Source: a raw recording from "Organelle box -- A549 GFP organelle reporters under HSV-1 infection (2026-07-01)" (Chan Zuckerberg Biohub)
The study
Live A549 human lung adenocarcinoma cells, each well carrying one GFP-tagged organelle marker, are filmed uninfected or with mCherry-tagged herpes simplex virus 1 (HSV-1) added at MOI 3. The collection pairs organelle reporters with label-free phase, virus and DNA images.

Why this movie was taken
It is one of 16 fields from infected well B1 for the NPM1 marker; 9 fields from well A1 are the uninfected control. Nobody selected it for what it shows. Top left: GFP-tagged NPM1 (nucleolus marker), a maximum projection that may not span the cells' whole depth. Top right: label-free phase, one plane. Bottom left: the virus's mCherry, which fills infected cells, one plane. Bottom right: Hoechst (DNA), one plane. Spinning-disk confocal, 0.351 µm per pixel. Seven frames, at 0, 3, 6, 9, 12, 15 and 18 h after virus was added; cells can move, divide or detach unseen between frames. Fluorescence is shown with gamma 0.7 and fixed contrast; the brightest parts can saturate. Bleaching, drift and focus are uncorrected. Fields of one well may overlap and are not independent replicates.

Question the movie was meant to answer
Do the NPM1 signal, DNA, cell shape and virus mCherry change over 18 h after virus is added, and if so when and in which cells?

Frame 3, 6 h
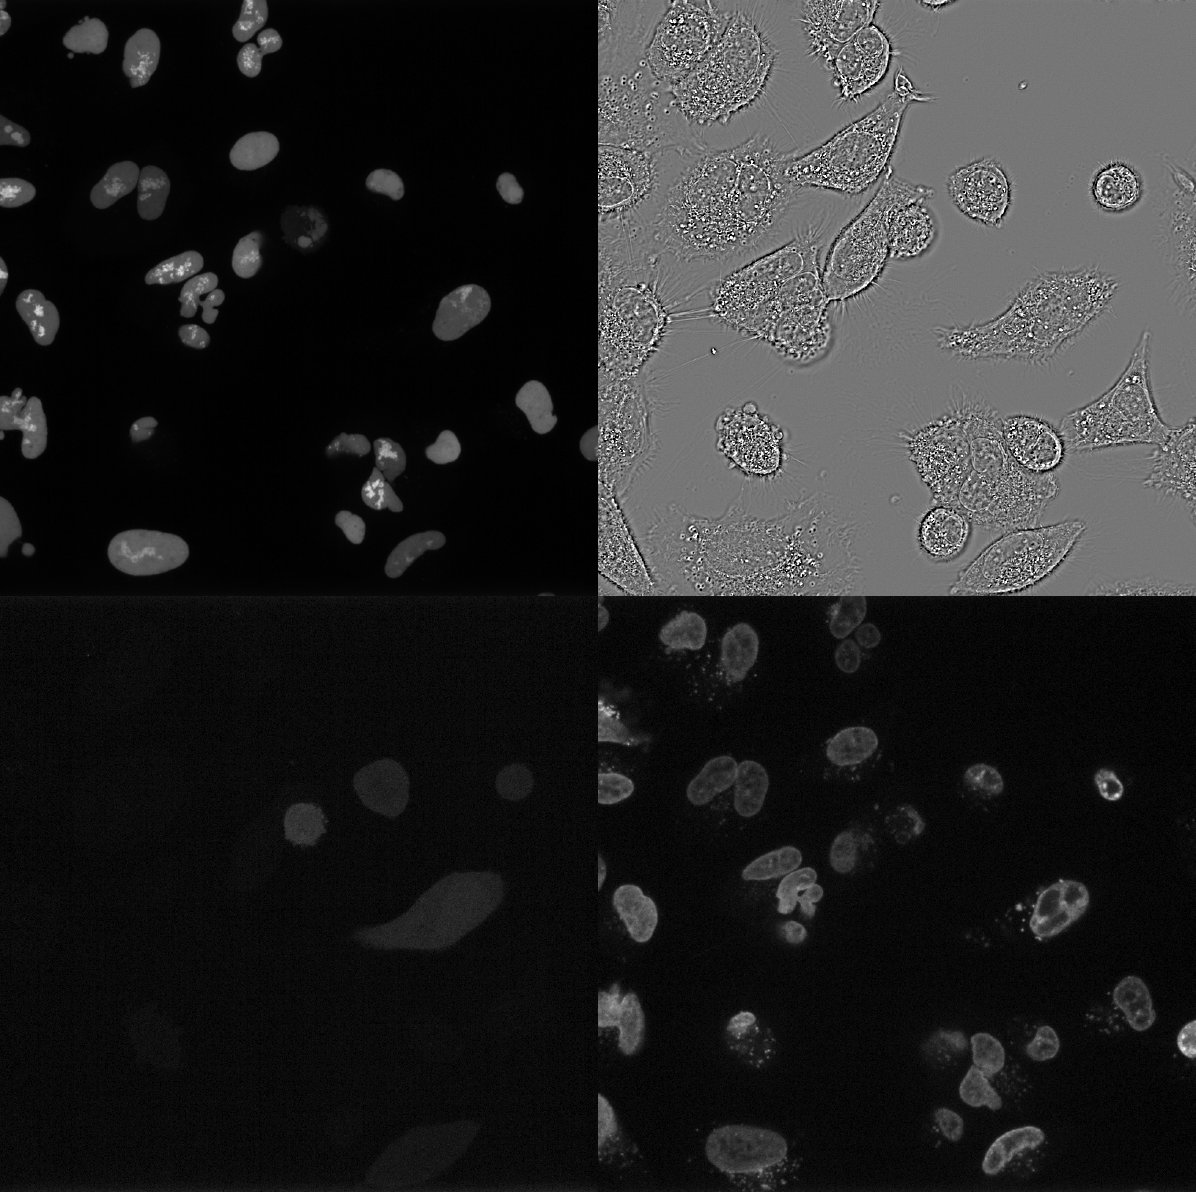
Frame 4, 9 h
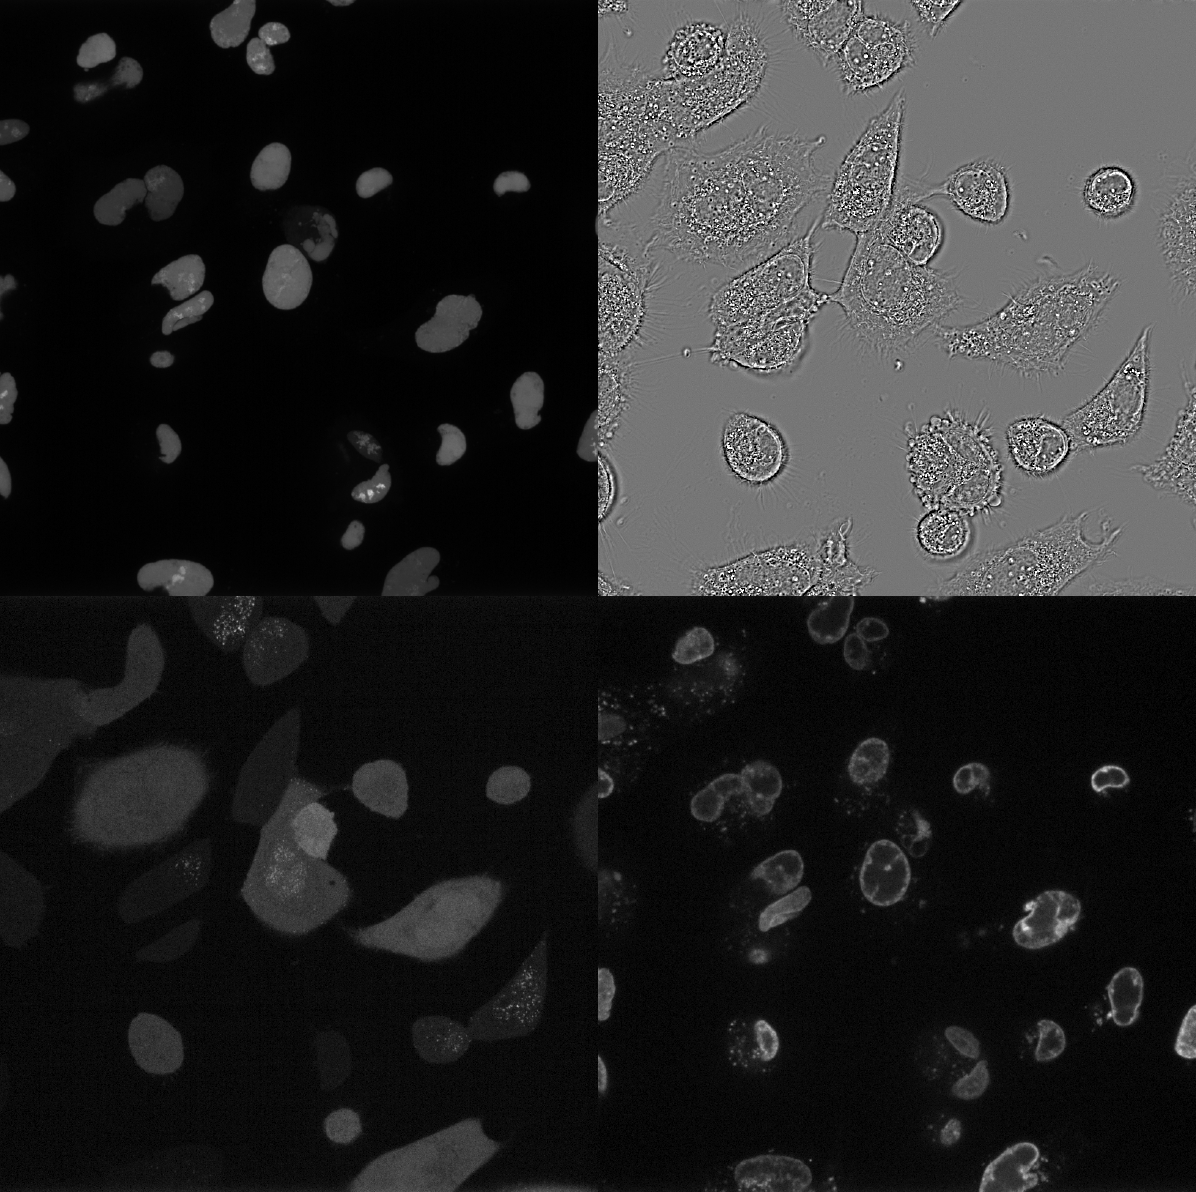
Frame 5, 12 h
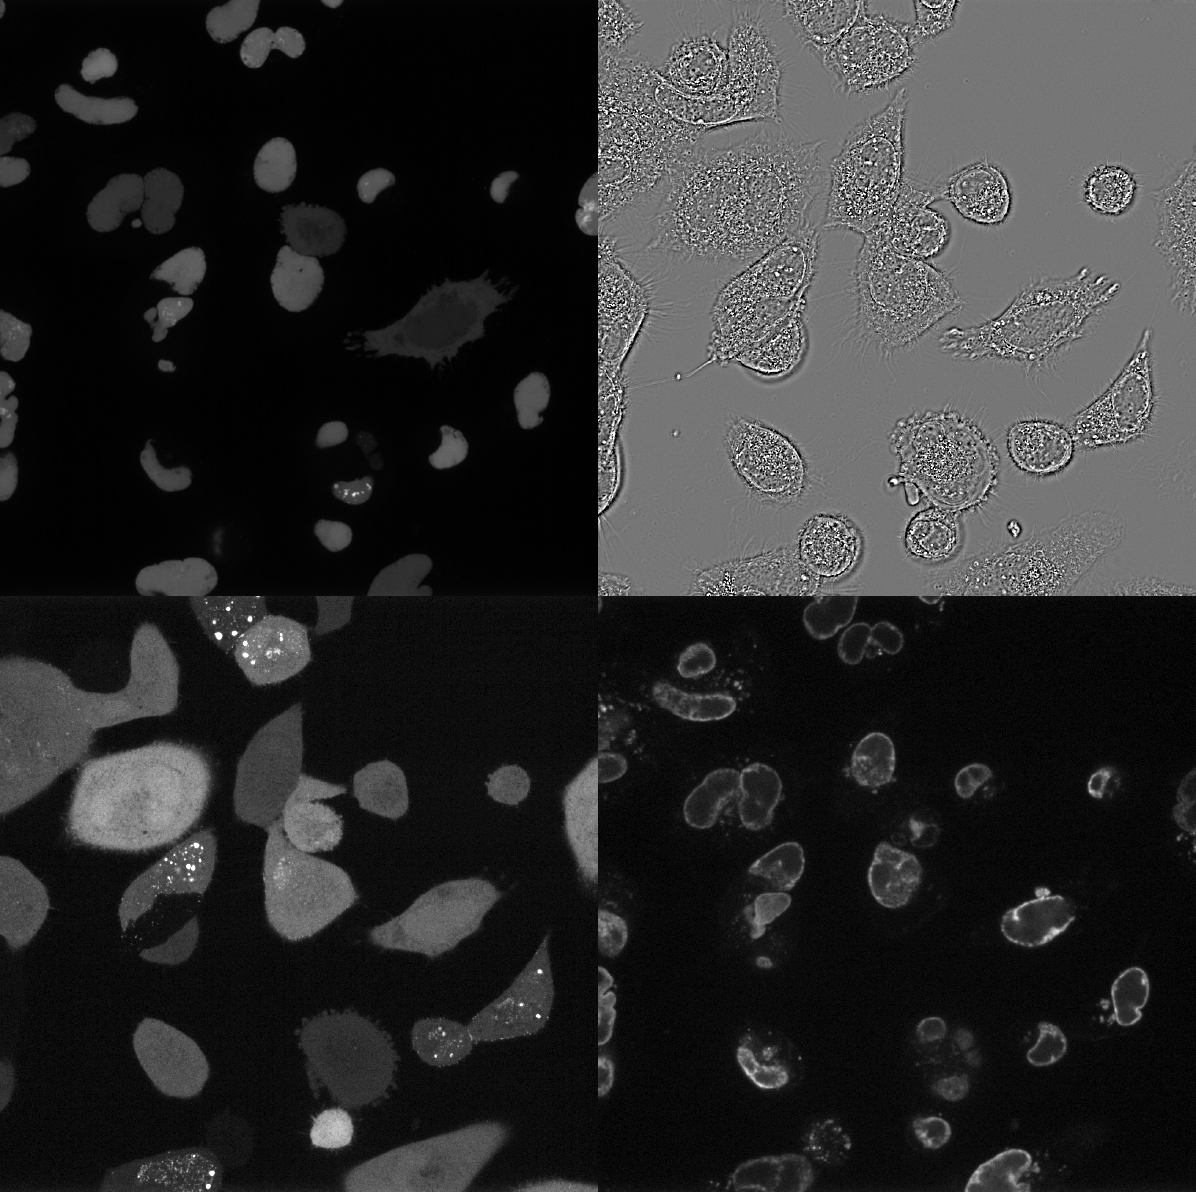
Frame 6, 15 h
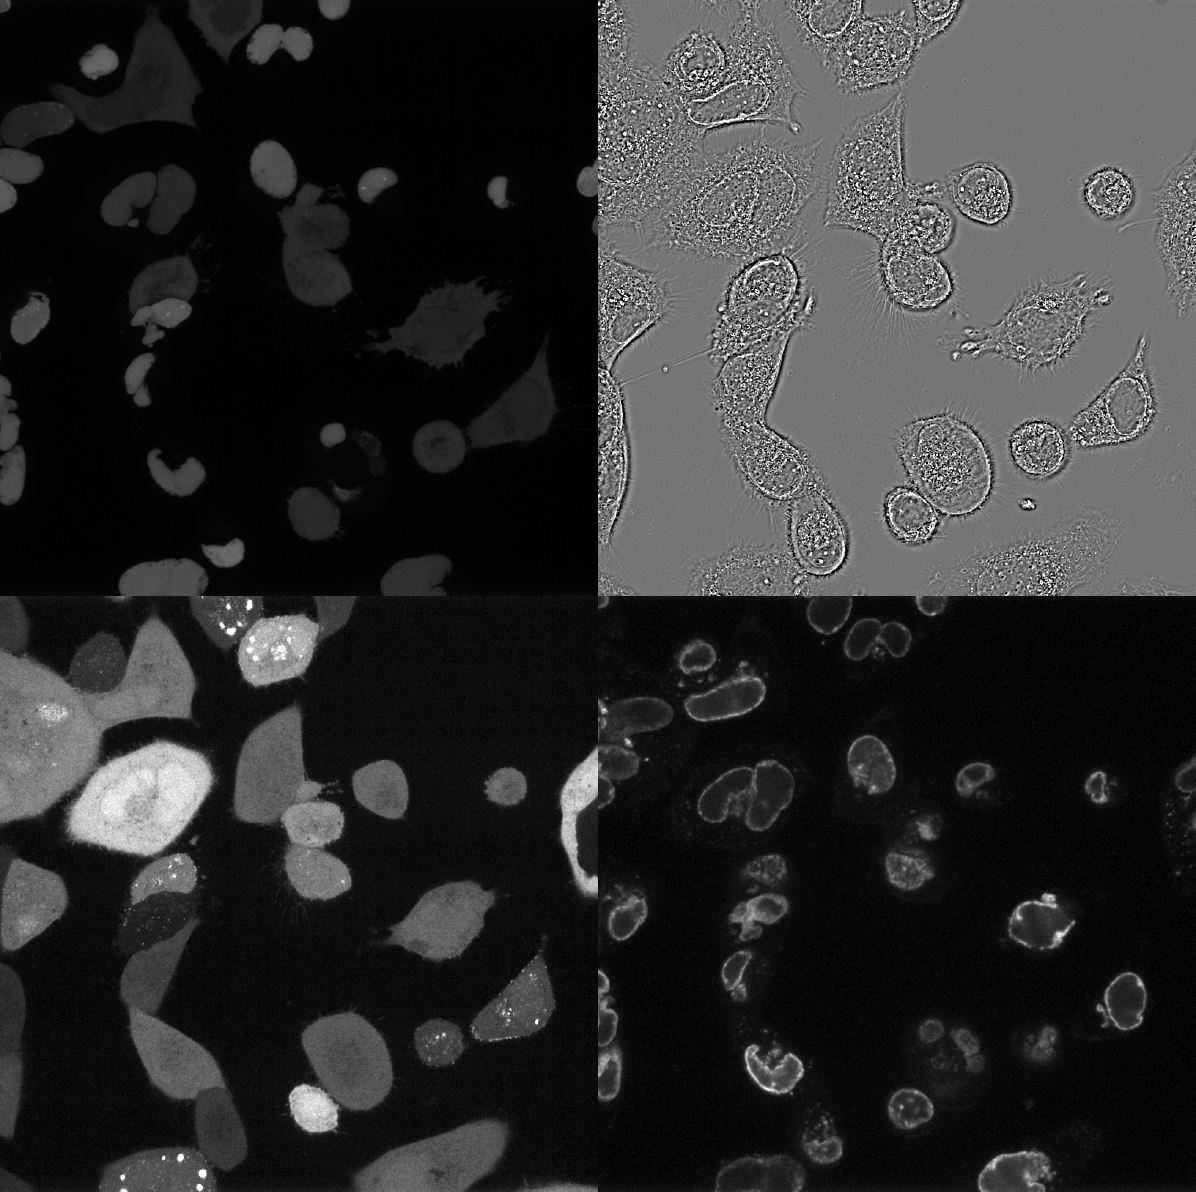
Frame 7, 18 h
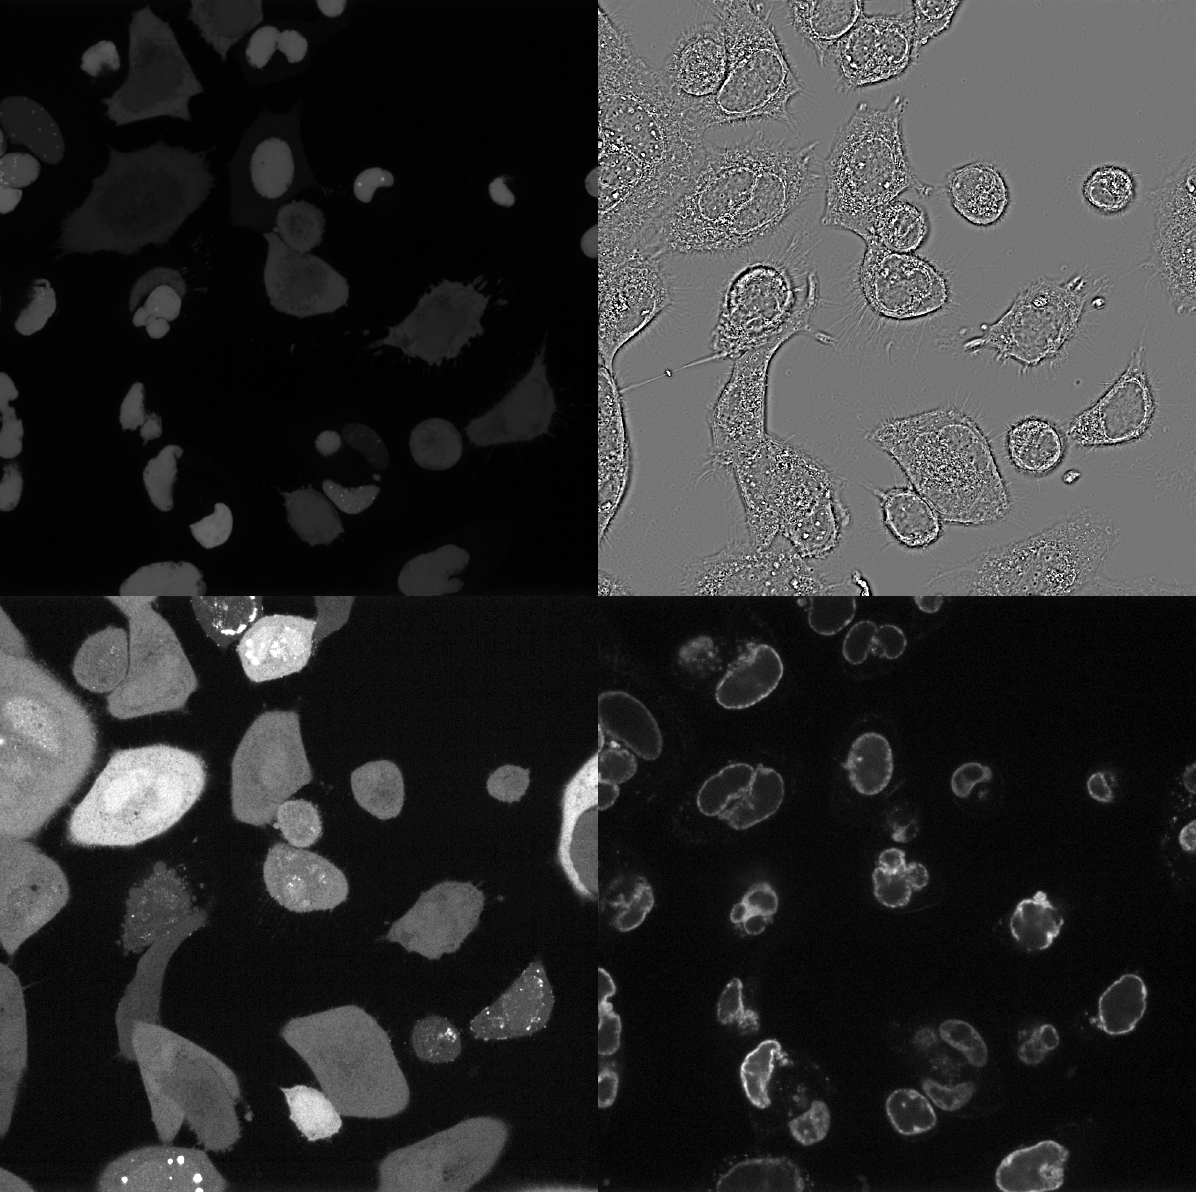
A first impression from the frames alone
After leaving the nucleus, NPM1 becomes lower in nucleus than cytoplasm although the chromatin rim persists. Frames: NPM1 fills the cytoplasm while the nucleus is dimmer (about 0.6 to 0.8 in the notes), and Hoechst rims remain. mCherry is not similarly depleted in those nuclei. Established: NPM1 shuttles and is normally imported and held by RNA or protein binding. Inference: passive leakage alone should approach equality, so lost import with continued export, cytoplasmic retention on RNA or viral protein, or occupied nuclear volume may act. The elongated cell's ratio rises toward 0.9 by 15 h, so inversion may be a passing stage.

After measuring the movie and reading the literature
Nucleolar protein leaves infected nuclei, becoming scarcer inside
Late in herpes infection a protein normally kept in the nucleus spreads through single whole cells, and in 7 of the 14 released cells that could be measured reliably it ends up at least about a fifth more dilute in the nucleus than in the nearby cytoplasm, although a sharp DNA rim remains; why is untested.

The cause is not testable here: there is no envelope or pore marker, no size-matched tracer, no export block and no z-resolved image. What can be judged is whether the nuclear deficit exists, and it does, in a subset of cells.

NPM1 normally sits in nucleoli and nucleoplasm. In this infected field many nucleoli dissolve, NPM1 fills the nucleus evenly, and from 12 h single cells release it into the whole cell between frames, while neighbours do so later or not at all. In the elongated cell at 12 h the nucleus has 0.70-0.77 of the perinuclear cytoplasmic GFP, and the binucleate cell at 18 h has 0.70-0.81. The branched cell is near equal at 15 h and lower at 18 h (0.64-0.90 by mask). mCherry in these nuclei is not depleted, and Hoechst rims are sharp.

At 18 h in four infected fields of one well I listed 26 released cells. Twenty gave a value: 11 below 0.9, six near 1, three above 1.1. Of 14 with consistent masks, seven stay below 0.82 in every setting, two are borderline and five are 0.90-1.12. A poorer ring gave median 1.06, so the fraction is soft. "Passing stage" is not supported: two cells rise, two fall.

Could the projection make this? GFP is a maximum projection, which should mask a nuclear deficit in flat cells, but thick perinuclear cytoplasm might exaggerate it, and mCherry is a single plane. The direction is credible; the size is not exact.

Projected GFP is about conserved in the two cells that could be summed, so the pool moved. The first reader argued that leakage should end at equality. That requires equal access: in four uninfected mitotic cells, lacking an envelope, the chromosome region is already 0.83-1.05. A nucleus full of viral material might likewise exclude NPM1. The clear infected cells, 0.66-0.77, are lower, which leaves export or cytoplasmic binding open at about 25%.

Two uninfected movies contain mitotic cells with whole-cell GFP and at least two interphase cells with faint leakage, one at a blebbed nucleus that was clear at 6 h. None showed an inverted, rimmed interphase nucleus. So leakage is not special to infection; near-complete release with inversion was seen only in infected cells here.

UL24-dependent redistribution of NPM1 by HSV-1 is known, and pore impairment is known. What remains new is late cell-by-cell release with a nuclear deficit in a subset. The 2011 Virology paper cited in a check was not available, and I searched open papers only. The archive's 3D stacks could settle the deficit's size.

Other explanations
1. Continued export with import lost. For: inversion already in the first frame after release in the elongated and binucleate cells. Against: about half of measured cells are near or above 1, and drift goes both ways; no export block. About 15-20%.
2. Cytoplasmic retention on RNA or viral protein (US11 binds NPM1, PMC4704560). For: a partner exists. Against: smooth cytoplasm, untested here. About 10%.
3. Projection or geometry. GFP is a maximum projection and mCherry one plane. Cytoplasm above and below a nucleus should hide a deficit; thin edges raise the ratio, thick perinuclear cytoplasm could lower it. It can change the size and the count, less easily the sharp dark nuclei in flat cells. About 5-10%.
4. Mitosis. Explains fully spread uninfected cells. The named infected nuclei are rimmed and round or oval. Rejected for the named cells.
5. Ordinary transient nuclear leak. Faint cytoplasmic GFP occurs in uninfected A_1_8, once beside a blebbed nucleus whose cytoplasm was clear again at 6 h, so leakage itself is not infection-specific. Those nuclei stayed far brighter than the cytoplasm.
6. Bleed-through, saturation, gamma: rejected. Gross cell lysis: unlikely, mCherry is kept in the elongated cell (196, 207, 203).

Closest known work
Nearest opened: PMC3019417: HSV-1 redistributes B23/NPM1, needing UL24. Same protein and virus; a short abstract, with no late cytoplasmic release, nuclear deficit or live single cells. What is left as new: the cell-by-cell late release to the cytoplasm and the nuclear deficit in a subset.
PMC6584977 (passages): HSV-1 impairs and dilates nuclear pores; fixed Vero cells, no NPM1. Closest mechanism.
PMC10535440 (passages): nucleolin dispersal through the nucleoplasm at 18 hpi; cites Lymberopoulos et al. 2011 (Virology) on UL24, B23 dispersal and nuclear egress, the likeliest place for overlap and not readable here.
PMC4704560 (passages): US11 binds NPM1; NPM1 mainly nucleolar in transfected cells.
PMC5378911 (passages): marginalised chromatin and enlarged infected nuclei, matching the rims.
PMC7575006 (abstract only): circovirus moves NPM1 to nucleoplasm and cytoplasm.
PMC3737158 (abstract only): rhinovirus protease cleaves nucleoporins and mislocalises nuclear proteins.

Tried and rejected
A check segmentation missed edge, overlapped and dim nuclei. A check rings ran onto thin edges (mCherry ratios up to 4). A check still had partial nuclei and neighbour contamination. In a check, values from one or two settings, or with masks drawn onto a neighbour (main 232,14; B_1_11 189,525), were left out of the 14 but kept in the 20; this choice was made by eye. The B_1_0 cell at (177,111) was kept although its mask touches a neighbour, because a check gave the same value (0.65). Whole-cell sums for cells touching neighbours were discarded. The idea that inversion is a general passing stage failed (2 rise, 2 fall). My first report said uninfected cells with cytoplasmic GFP were mitotic; a second control movie showed faint interphase leakage too, so I corrected that. The automatic object counts in a check include background haze and fragments and are not cell counts. mCherry is an imperfect tracer: single plane, smaller than NPM1-GFP, slightly nuclear-biased, punctate.

